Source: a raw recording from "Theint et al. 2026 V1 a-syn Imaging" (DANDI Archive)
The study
Thy1-jRGECO1a mice were injected in primary visual cortex (V1) with alpha-synuclein pre-formed fibrils, which seed aggregates like those in Lewy body dementias, or with a control solution, and imaged awake through a cranial window over the following months.

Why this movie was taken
It is one of many recordings, with gratings or a black screen, made to compare neuronal activity between groups and over time; it was not chosen for what it shows. Mouse 969, awake and head-fixed, 1 month after injection; which injection is not stated. Upper layers of V1. jRGECO1a is a red calcium indicator that brightens in neurons and their processes when they fire; aggregates are not reported. Left: fluorescence, fixed contrast. Right: same field, rise above each pixel's 30th percentile in the clip, black 0% to white +71%; faint flickering grain is photon noise. By protocol, gratings in one of 8 directions drifted for 1 s, with 3 s of gray between; onsets and directions are unknown. The 150 frames span 0 to 59.6 s, each averaging 4 raw frames taken at 10 Hz (0.4 s per frame), an excerpt of a longer recording. Frames were rigidly aligned; motion in depth remains, bleaching is uncorrected. Pixels 1.1 µm.

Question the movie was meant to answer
Which neurons in this field change their calcium signal while gratings are shown, when, and how often?

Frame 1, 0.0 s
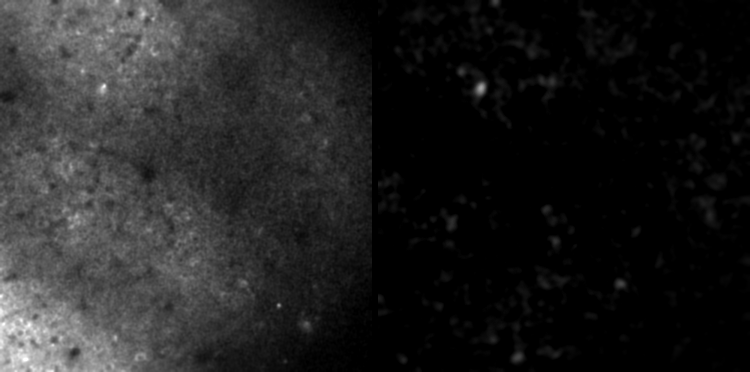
This is a patch of upper-layer visual cortex in an awake mouse, where neuronal cell bodies sit in a dense felt of dendrites and axons, the neuropil. When a neuron spikes, voltage-gated channels let calcium in. jRGECO1a binds it and brightens within a fraction of a second, then fades more slowly as pumps clear the calcium, so each 0.4 s frame pools spikes rather than resolving them. In mouse V1 generally, many neurons prefer particular grating directions and fire sparsely, so a drifting grating should recruit only a subset. The recording asks which cells respond here, and how often, a month after an injection whose identity is not given.

At this moment the network is mostly quiet. One compact source, in the upper part of the field, stands clearly above its own baseline; it is probably a small soma or a thick dendrite caught mid-transient. Weaker, scattered rises elsewhere could be neurites or noise. Resting indicator fills the neuropil unevenly, and the dark round gaps are probably unlabelled cell bodies, nuclei or vessels cut across. Few somata stand out, so much of the signal may come from processes. One frame cannot tell whether the active source is answering a grating or firing spontaneously.

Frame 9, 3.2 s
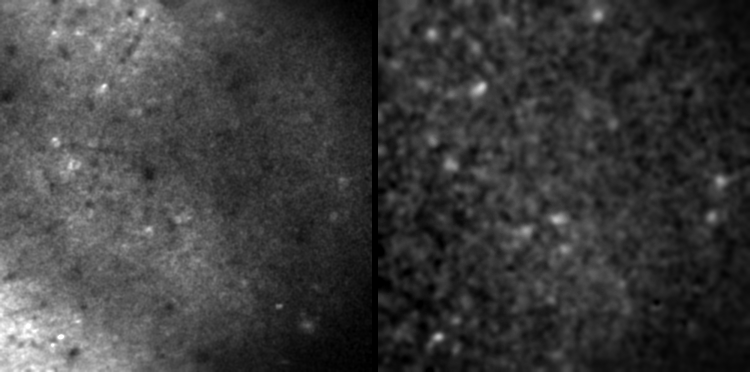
Activity passes from one small set of neurons to another, and then the whole neuropil brightens. The source active at the start fades by 1.2 s and is near baseline from 1.6 to 2.8 s. It rises again at 3.2 s, to about 50% above baseline, so it has fired in at least two separate bouts. Meanwhile a neuron lower in the field flares at 1.2 s, and a second mid-field neuron takes over from 1.6 s, is brightest at 2.4 to 2.8 s and then weakens, probably because continued spiking let calcium build up. Some sources are now rings around a dark centre, as expected if the indicator is kept out of the nucleus, so more somata contribute than I suggested earlier.

From 2.4 s, and much more strongly at 3.2 s, a diffuse rise spreads between the bright cells while several new ones join. This could be grating-driven input to many dendrites and axons, or arousal. The tissue also shifts slightly over these frames, so movement may contribute a little.

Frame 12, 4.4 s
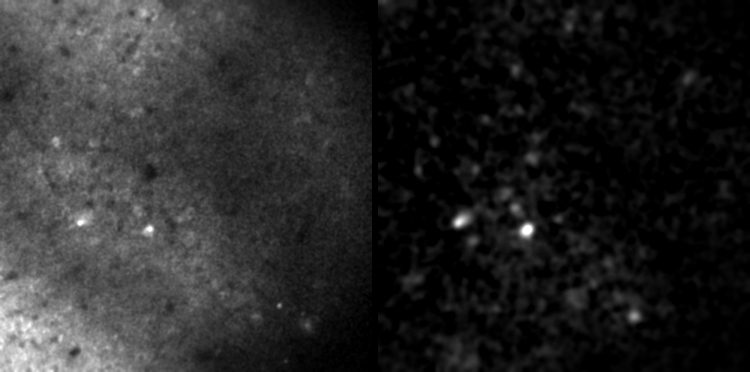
The diffuse neuropil signal collapses, leaving two neurons strongly active. The general rise persists through 4.0 s, then drops almost to baseline within one frame. In all it lasted from 2.4 to 4.0 s, somewhat longer than a 1 s grating, but its strongest part, from 3.2 s, lasted about 1 s; stimulus times are unknown.

Cells within it are not synchronous. The upper source stays bright at 3.6 s and has lost almost half its signal by 4.0 s. One soma in the middle of the field peaks at 3.6 s and is near baseline by 4.4 s, while another source above it brightens only at 4.0 s. Two neurons below climb from 4.0 s and are brightest at 4.4 s. They are the two that led earlier, at 1.2 s and at 2.4 to 2.8 s, so both fire a second bout just as the surrounding signal falls.

The fieldwide loss can be ordinary calcium clearance. In Thy1-jRGECO1a mice the signal after a grating halves in 0.11 to 0.18 s under anaesthesia [PMC6181368], so one 0.4 s frame can hold most of the decay.

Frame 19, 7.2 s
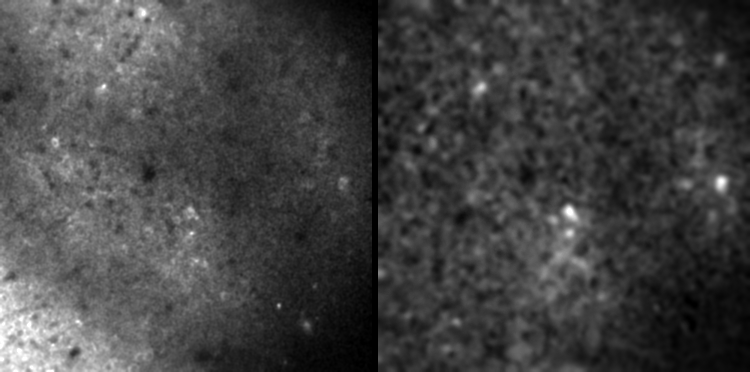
After the general rise ends, firing passes through a cluster of neighbouring neurons in the middle of the field, the network goes quiet, and then the whole neuropil brightens again. At 4.8 s one of the two neurons active earlier is already fading, while two sources beside the other, and a separate soma off to the side, flare. The animal probably moves in this frame, since the whole field blurs briefly, but these cells are still bright when it is sharp again at 5.2 s, so their activity is real. By 5.2 to 5.6 s they weaken one after another and an arc lights up next to the persistent neuron, either adjacent cells or one of its dendrites. That neuron dims and brightens again at 5.6 s, suggesting renewed spiking. By 6.8 s only weak signals remain.

At 7.2 s a diffuse rise returns with a close pair in the middle and faint branching processes below it. The upper source and a far-side soma, both raised at 3.2 s, return with it and are about 50% and 64% above baseline. The rise comes 4 s after the previous one, matching the 1 s grating plus 3 s gray cycle, and two individual cells repeat with it. Both facts strengthen the visual-drive reading. Two rises are not proof, though, and arousal could still contribute.

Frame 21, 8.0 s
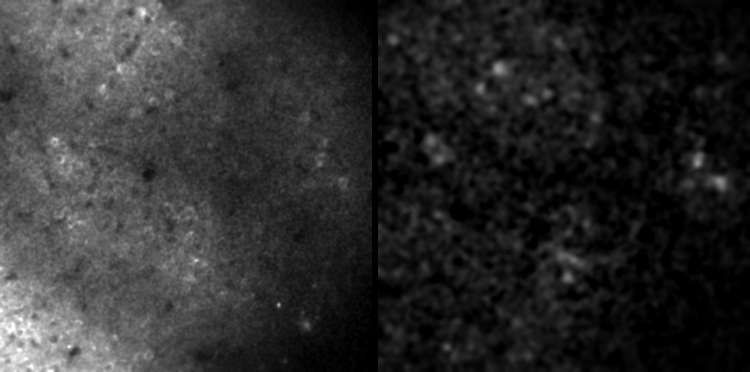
The neuropil's second rise fades over about a second, while a few neurons stay active and others join. The diffuse signal weakens at 7.6 s and is about a third of its peak by 8.0 s. A response to a 1 s grating that then clears quickly would have this time course, so the visual-drive reading stands.

Within the close pair, the upper source drops first and the lower is still bright at 7.6 s; both are near baseline by 8.0 s. The far-side soma holds its signal through 7.6 s and then loses half of it as a neighbour strengthens. A second upper source joins the recurring one at 7.6 s, and both have dimmed by 8.0 s, when a small group to the side appears.

The branching process weakens, then stands out again at 8.0 s, perhaps from renewed activity. The resting somata keep their sharpness throughout, so this turnover is probably cells starting and stopping rather than a change of depth.

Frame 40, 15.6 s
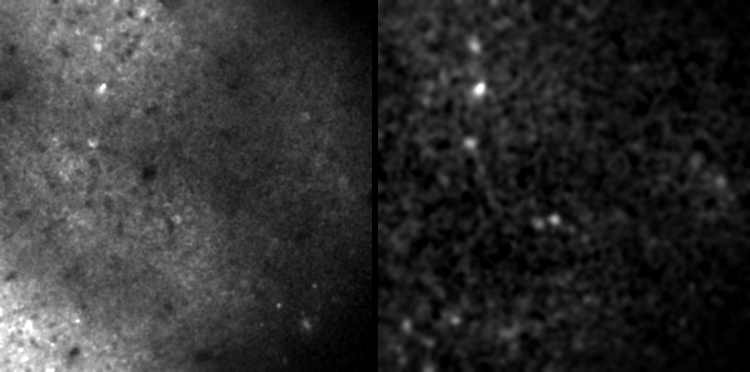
Different neurons take turns in brief, strong bouts between quiet spells, while a third and a fourth shared rise keep the 4 s spacing. At 8.4 s one upper soma flares to the top of the scale as its surround goes dark, and it is gone by 9.2 s, when hardly anything exceeds baseline. From 9.6 s the neuropil climbs, with a cluster of upper sources and a strongly active soma at the edge, and peaks at 11.2 s; by 12.0 s it has collapsed. By 13.2 s two other neurons dominate as a further rise appears. One is back near baseline at 14.4 s, as a short burst followed by calcium clearance would give, while a far-side soma, already active earlier, fades more slowly and brightens again at 14.8 s.

The upper source is silent through most of this but rises about 60% at 11.6 s and 67% at 15.6 s, with the neuropil raised at 11.2 and 15.2 s. Together with 3.2 and 7.2 s, these make four responses 4 s apart, which strongly favours grating drive for this source and for part of the diffuse signal. The 13.2 s rise falls between them, so other input must also move the network. A source at the lower edge, bright at 10.4 and 14.4 s, recurs at a different phase. A faint process, probably a dendrite, runs from another active source at 15.6 s.

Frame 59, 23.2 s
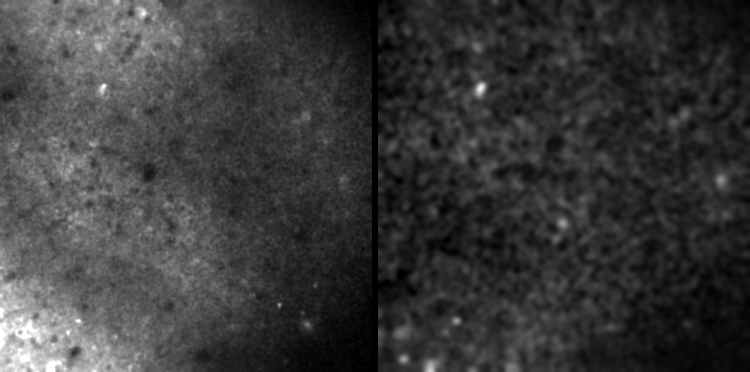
Neurons keep trading bouts around an upper source that is now clearly paced. It rises 67% at 15.6 s, 47% at 19.2 s and 55% at 23.2 s and is near baseline for most of the time between, extending its 3.2, 7.2 and 11.6 s appearances. That spacing is the 4 s stimulus cycle, so gratings are the likeliest cause. Since it answers every cycle so far, it is probably broadly tuned, or a process receiving mixed input; a narrowly direction-tuned cell should skip many trials. The far-side soma follows at 19.2 s and more weakly at 23.2 s, when a lower source joins.

In between, two mid-field neurons fire strongly at 16.8 s. One is nearly gone by 17.2 s, while the other stays near the top of the scale until 18.4 s as several cells across the far side join. This is the neuron already active in two bouts before 6 s, and its long firing does not follow the cycle. At 19.2 s a tight middle cluster takes over amid a diffuse rise.

At 20.8 s nearly the whole field falls below baseline. A fixed, calcium-independent spot keeps its brightness and the somata stay sharp, so this is probably a real lull in neuropil activity. Diffuse signal returns by 22.0 s with a strong source at the lower edge, which then dims.

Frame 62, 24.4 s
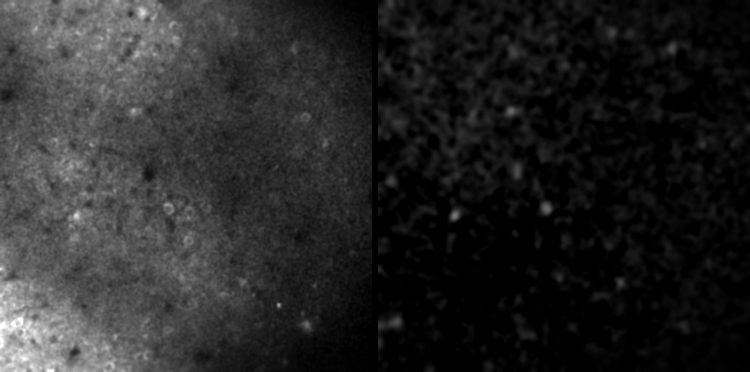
The network drops back toward rest, then two mid-field neurons light up on their own. The upper source and the far-side soma hold through 23.6 s, while a few ringed somata in the middle cluster rise weakly. By 24.0 s the diffuse neuropil signal has lost most of its rise and the upper source has fallen from 55% to 21% above baseline. The fast decay of jRGECO1a in this mouse line accounts for that, and the somata and the fixed spot look the same before and after, so there is no sign of a depth change. The upper source's pacing therefore does not need refocusing to explain it.

At 24.4 s a ringed soma in the middle cluster and a compact source to its side brighten over a dark background. The compact source is at the place of the neuron that flared at 12.8 to 13.2 s and 16.4 to 16.8 s. Neighbouring rings are also sharp yet rise little, so a fresh bout of spiking is the likely cause.

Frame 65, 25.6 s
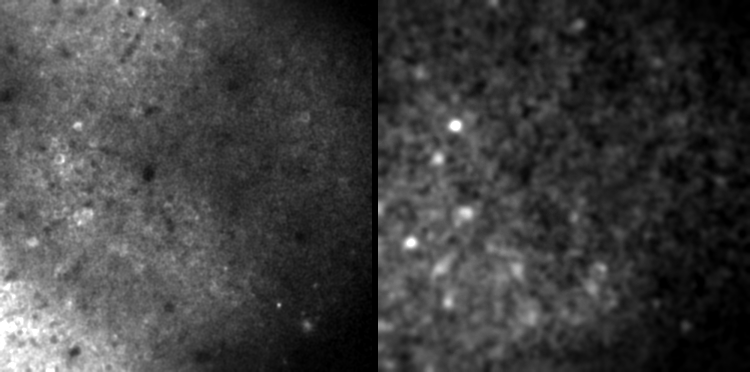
The network falls almost silent, then a new set of neurons fires together as the neuropil brightens around them. At 24.8 s nearly the whole field drops below baseline. The fixed spot holds its brightness and the resting somata their sharpness, so this is probably a real fall in neuropil calcium. The ringed soma and its companion stay faintly above it while dimming, as calcium clearance after a short bout would predict.

At 25.2 s one upper neuron flares briefly and a weak diffuse signal returns. By 25.6 s that neuron has faded, while four compact sources brighten on the near side, two very strongly. One of them lies next to the earlier companion and is probably a neighbour. Elongated sources and a thin strand below them are probably dendrites.

This bout comes 2.4 s after the last paced response, in the gap between cycles, and the paced upper source takes almost no part. Arousal or internally generated activity is therefore likelier than a grating. The brightest sources exceed the surrounding rise by far, which favours real spiking.

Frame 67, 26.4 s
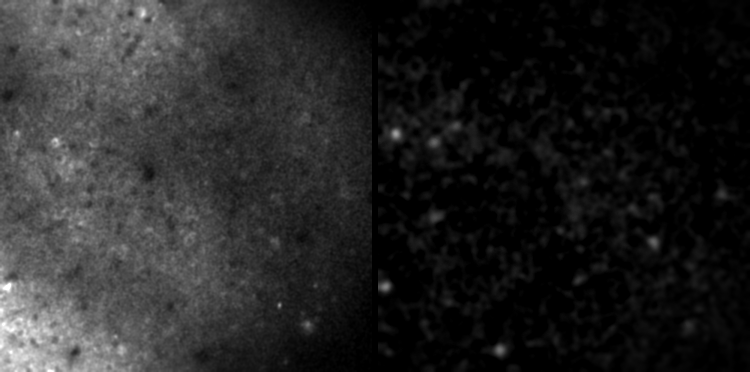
The joint bout breaks up within a second, and the network returns close to rest. The two strongest neurons part ways: at 26.0 s one still stands more than 50% above baseline while the other has fallen to about 40%, and both are nearly gone by 26.4 s, as calcium clearance after short bursts would give. One elongated source below them stays bright but becomes compact, so it may be a small soma or a dendrite. The thin strand now stands out as a continuous hooked process with a compact source at one end. That supports a dendrite carrying calcium along its length, though no parent soma can be identified.

By 26.4 s the hook and nearly all the near-side group have vanished along with the diffuse neuropil signal. Decay this fast is ordinary for jRGECO1a in this line, and the field's resting structure does not change. A near-edge source that appeared at 26.0 s persists, while a far-side soma and two lower sources stand out, probably as newly firing cells.

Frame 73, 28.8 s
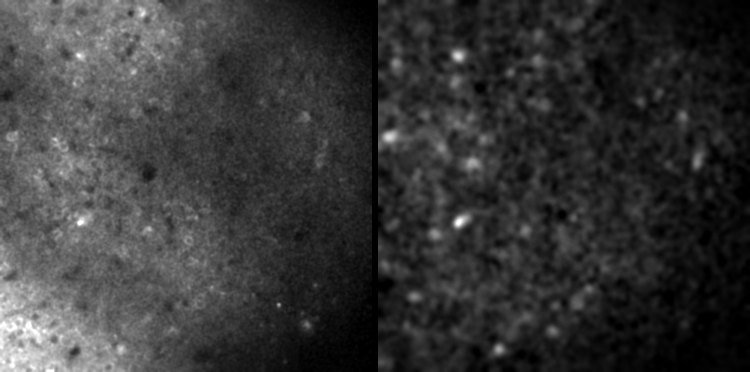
Activity recovers from near-silence, first as a flickering network-wide rise and then as strong signals in a few cells. At 26.8 s one mid-field source brightens over a dark background, then is lost as the neuropil lifts at 27.2 s. That lift falls on the 4 s rhythm, and the paced upper source rises with it, by about 30% from 27.2 to 28.0 s, weaker than before. The diffuse signal weakens at 27.6 s, returns at 28.0 s, dips at 28.4 s and returns at 28.8 s. Gratings every 4 s would not produce the later swings, so fluctuating arousal or internally generated activity is more likely for them.

Three neighbouring compact sources flare together at 28.4 s while the diffuse signal is low, so the surrounding rise does not explain them. One of them is the mid-field neuron that fired for so long at 17 to 18 s. By 28.8 s one stays bright, that neuron leaves only a trace and the third is gone, which short bursts and fast clearance would allow.

A second upper source, above the paced one, is bright at 28.0 s, dims and brightens again at 28.8 s, when a far-side elongated process also appears. Renewed spiking probably explains this.

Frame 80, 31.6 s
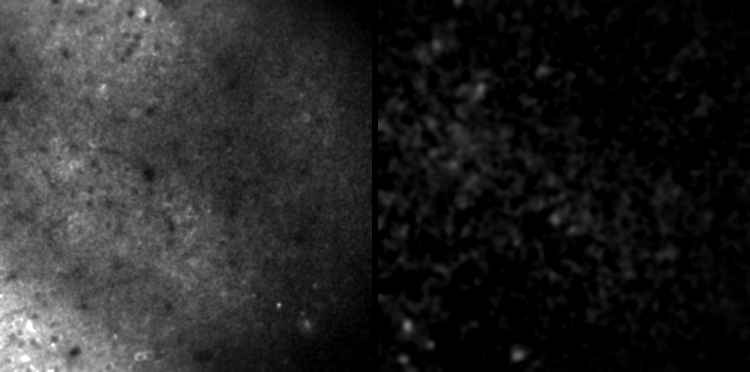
The network's shared bout peaks and then winds down, ending with much of the field near or below baseline. The mid-field source that dominated at 28.8 s fades over the next 0.8 s, while a near-edge neuron flares at 29.2 s and then weakens. By 29.6 s, as the neuropil stays raised, a lower soma stands out and a very strong source appears at the lower edge. At 30.0 s an upper soma and another lower one flare. These staggered peaks suggest separate bouts of spiking within a common rise.

Nearly all of this is gone by 30.4 s. The resting somata look the same as before, and a far-side soma stays recognisable as a ring while its signal weakens, so calcium clearance explains the loss.

At 30.8 s the neuropil lifts again with almost no strong somata, then fades first on the near lower side. Weak input to dendrites and axons could do this. The paced upper source follows at 31.2 to 31.6 s, on its 4 s schedule but only about 22% above baseline, its weakest response yet. Otherwise only faint lower-edge sources persist at 31.6 s.

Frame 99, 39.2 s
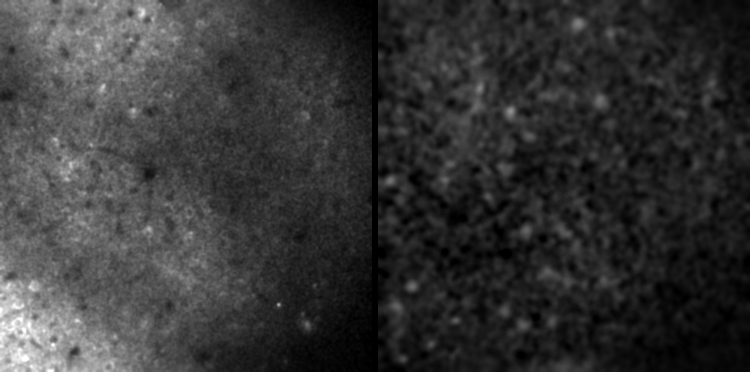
Individual neurons fire strongly against a quiet background before a broader rise in the neuropil. At 32.0 s almost the whole field is below baseline. One of the faint lower-edge sources, or a cell right beside it, is a bright ringed soma at 32.8 s. By 34.0 s it is back near baseline, and a ringed soma on the near side and a compact far-side source have flared instead. Both are lost by 35.2 s, as ordinary calcium clearance after short bursts would give.

A weak diffuse rise at 35.2 s falls on the 4 s rhythm, and the paced upper source answers it at 35.6 s, by about 32%. The neuropil then drops below baseline before a stronger rise at 36.8 s, off the rhythm and concentrated in the lower middle around a bright source and its dimmer neighbours. This regional pattern could mean shared local input.

At 38.0 s almost the whole field is below baseline again; there is a hint of slight movement here, so part of this loss may not be neural. By 39.2 s the neuropil has recovered with the paced source, about 30% above baseline, and only scattered, modest others. That is again on the rhythm, and shows that a grating-timed rise need not involve widespread somatic firing.

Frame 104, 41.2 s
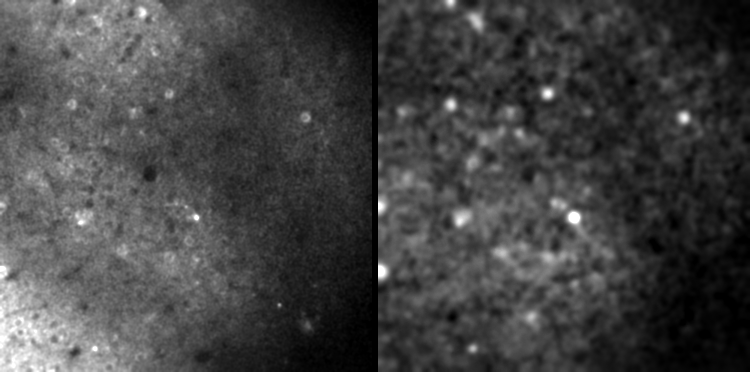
The network swings from near-silence into a broad bout that recruits several separate somata. The neuropil sinks at 39.6 s and lifts at 40.0 s with a strong upper neuron, not the paced one, and a far-side soma. At 40.4 s most of the field is below baseline, least so toward the upper near side: total signal has dropped 14% in one frame. Fast clearance in this mouse line can do that after synchronous input ends. The fixed spot loses only about 4% and the somata stay sharp, which argues against depth motion or light absorption. The upper neuron stays bright through this loss and fades by 40.8 s, a separate transient of its own.

At 40.8 s the neuropil recovers and two mid-field sources flare. By 41.2 s the compact one is stronger, with small beads beside it that may be dendrite. Two upper ringed somata join, one of them the cell that flared at 8.4 s, and so does a second far-side soma. That far-side ring was already recognisable while dim, so spiking explains its brightening.

The neuropil peak at 41.2 s is the largest so far, yet it comes about 2 s after the last paced response, and the paced source rises only weakly with it. Internally generated activity or arousal is therefore likelier than a grating.

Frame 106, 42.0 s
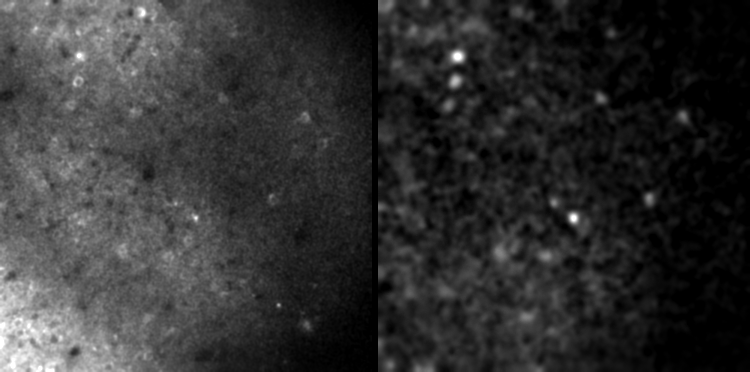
The shared bout breaks up within a second, while one mid-field source outlasts it and a new upper pair takes over. The compact source stays very bright at 41.6 s as the neuropil and most somata around it drop, and it is only somewhat dimmer at 42.0 s. It has been active since 40.8 s, so continued spiking probably sustains it; one bead beside it fades and then stands out again, which could be dendrite.

The two upper somata weaken at 41.6 s, and near-edge sources are lost almost entirely. By 42.0 s a compact source and a crisp ringed soma flare on the upper near side, with two weaker sources toward the far side. The far-side soma dims in steps, as clearance predicts, and its ring becomes a partial cap as it does. The field's fixed structure otherwise holds, so this is probably one set of cells falling silent as another fires.

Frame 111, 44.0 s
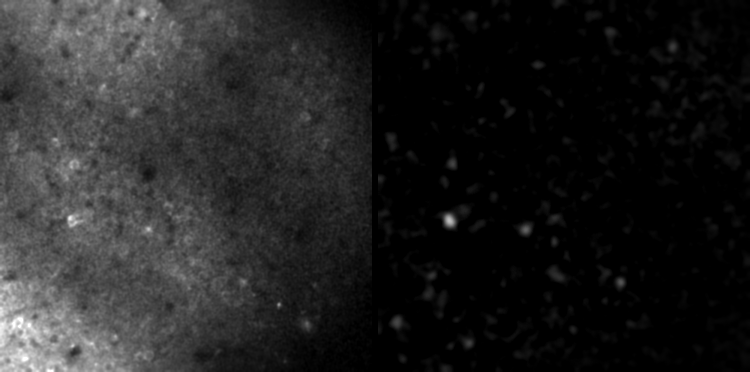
The shared bout dies out as firing passes briefly through other neurons, and the network ends with almost the whole field below baseline. By 42.4 s the persistent mid-field source has faded sharply. The upper ringed soma is lost within the same frame while its compact partner only dims. Its outline disappears too, as it should when calcium falls, because jRGECO1a is dim at rest.

At 42.8 s a ringed upper soma and a near-edge neuron flare, with a weaker lower source. The ringed soma is the one that fired at 8.4 and 41.2 s, so it recurs. Their signals collapse by 43.2 s, yet its ring stays recognisable, which makes a real, brief transient the best reading. The paced upper source rises only about 20% at 43.2 s, on schedule but weak.

Three mid-field sources emerge by 43.6 s; two remain visible at 44.0 s as the diffuse signal vanishes. A strong near-side source then lights up with a short forked extension, probably a soma or dendrite carrying calcium. Its rise against the fieldwide drop favours spiking.

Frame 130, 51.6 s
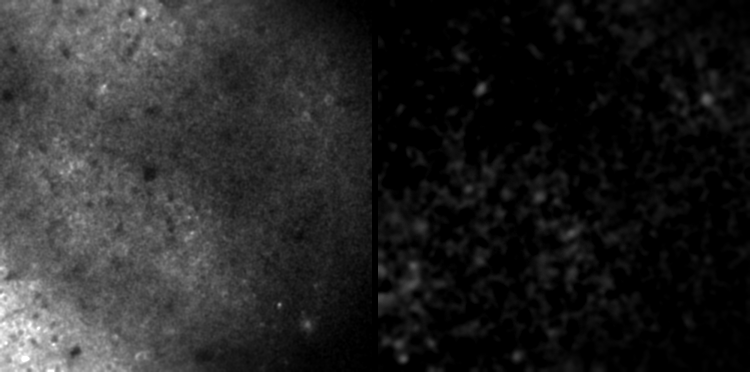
The network falls silent apart from isolated neurons, then recovers in a weaker, patchy bout. The lull is the deepest of the movie so far: the signal falls to about 11% below baseline at 44.8 s and stays low until 47.6 s. One far-side upper soma is bright at 45.2 s against this background, which favours spiking. It is gone by 46.4 s, when a small ringed soma in the lower middle shows faintly. The resting somata stay sharp and the fixed spot is little changed, so network activity has probably dropped, perhaps with a change in arousal.

The paced upper source is off schedule here. It flickers at 46.0 s, is silent at 47.2 s when a response was due, and then stays raised, by up to 36%, from 48.0 to 49.2 s with a neighbour beside it. The neuropil rises by 48.0 s, mainly in the upper and outer field, and by 49.2 s in the middle, as different local inputs might produce.

At 49.6 to 50.0 s the mid-field neuron of the long 17 to 18 s bout fires at nearly full scale while the neuropil falls, and it is still above baseline at 50.4 s. The paced source is back at 51.2 s, about 35% above baseline and on its 4 s schedule, and has weakened by 51.6 s.

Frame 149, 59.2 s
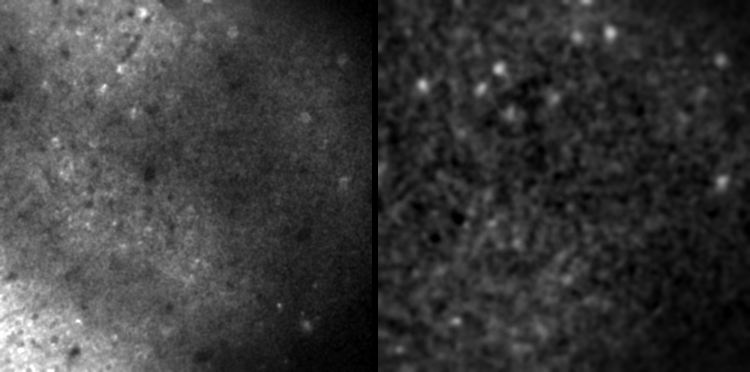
The population cycles through separate small groups of neurons while one mid-field neuron stays active across several of them. That neuron is raised at 54.0 s, rises again from 55.2 s and holds near the top of the scale from 56.0 to 57.6 s. It is still above baseline at 58.0 s, when nearly all the neuropil has collapsed. Repeated or continued spiking must sustain it, since the indicator alone would have decayed; by 59.2 s it is lost in the diffuse rise. It is the same cell that fired at 17 to 18 s and at 50.0 s, and its firing ignores the 4 s cycle.

Other bouts are shorter. Two upper ringed somata and a near-corner group flare at 53.6 to 54.0 s, and another upper soma at 55.2 to 55.6 s; each is gone within about a second. Two touching ringed somata at the lower edge stand out at 58.0 s, and at 59.2 s a scattered upper and far-side set joins as the neuropil rises.

The paced upper source returns at 55.2 s, to about 50%, and at 59.2 s. It is missing at 52.8 and 56.8 s despite raised neuropil, so it does not simply follow the diffuse signal. The 4 s spacing has now held across most of a minute, and grating drive is much the likeliest explanation.

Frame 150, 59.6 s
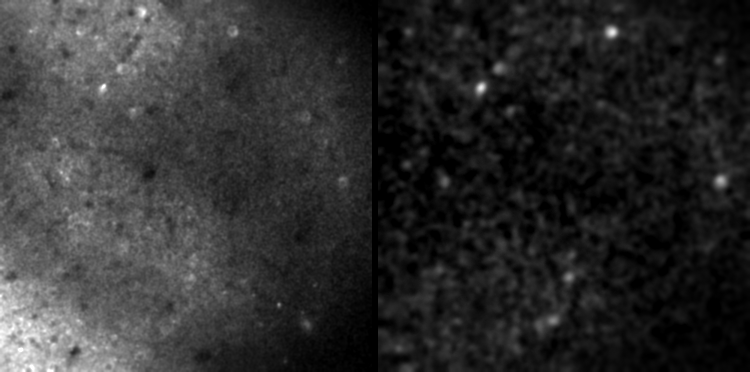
The neuropil falls back within one frame, leaving a few neurons still active. Several upper sources drop sharply or vanish, but the paced upper source climbs from about 39% to 51% above baseline, an upper ringed soma strengthens from about 45% to 54%, and the far-side soma holds at about 40%. Their signals against the falling surround favour fresh or continued spiking. The paced source and the far-side soma peak together here as they did in the early cycles. Weak sources also emerge in the middle and lower field, too faint to call new firing with confidence.

The losses are no faster than jRGECO1a can decay in this line, and the resting structure of the field does not change between the two frames, so a depth shift is not needed.

The clip ends with small, changing sets of active cells, a few of them locked to the 4 s cycle and most not. Without onset times and directions, it can show timing that fits the gratings but cannot give any cell's tuning.

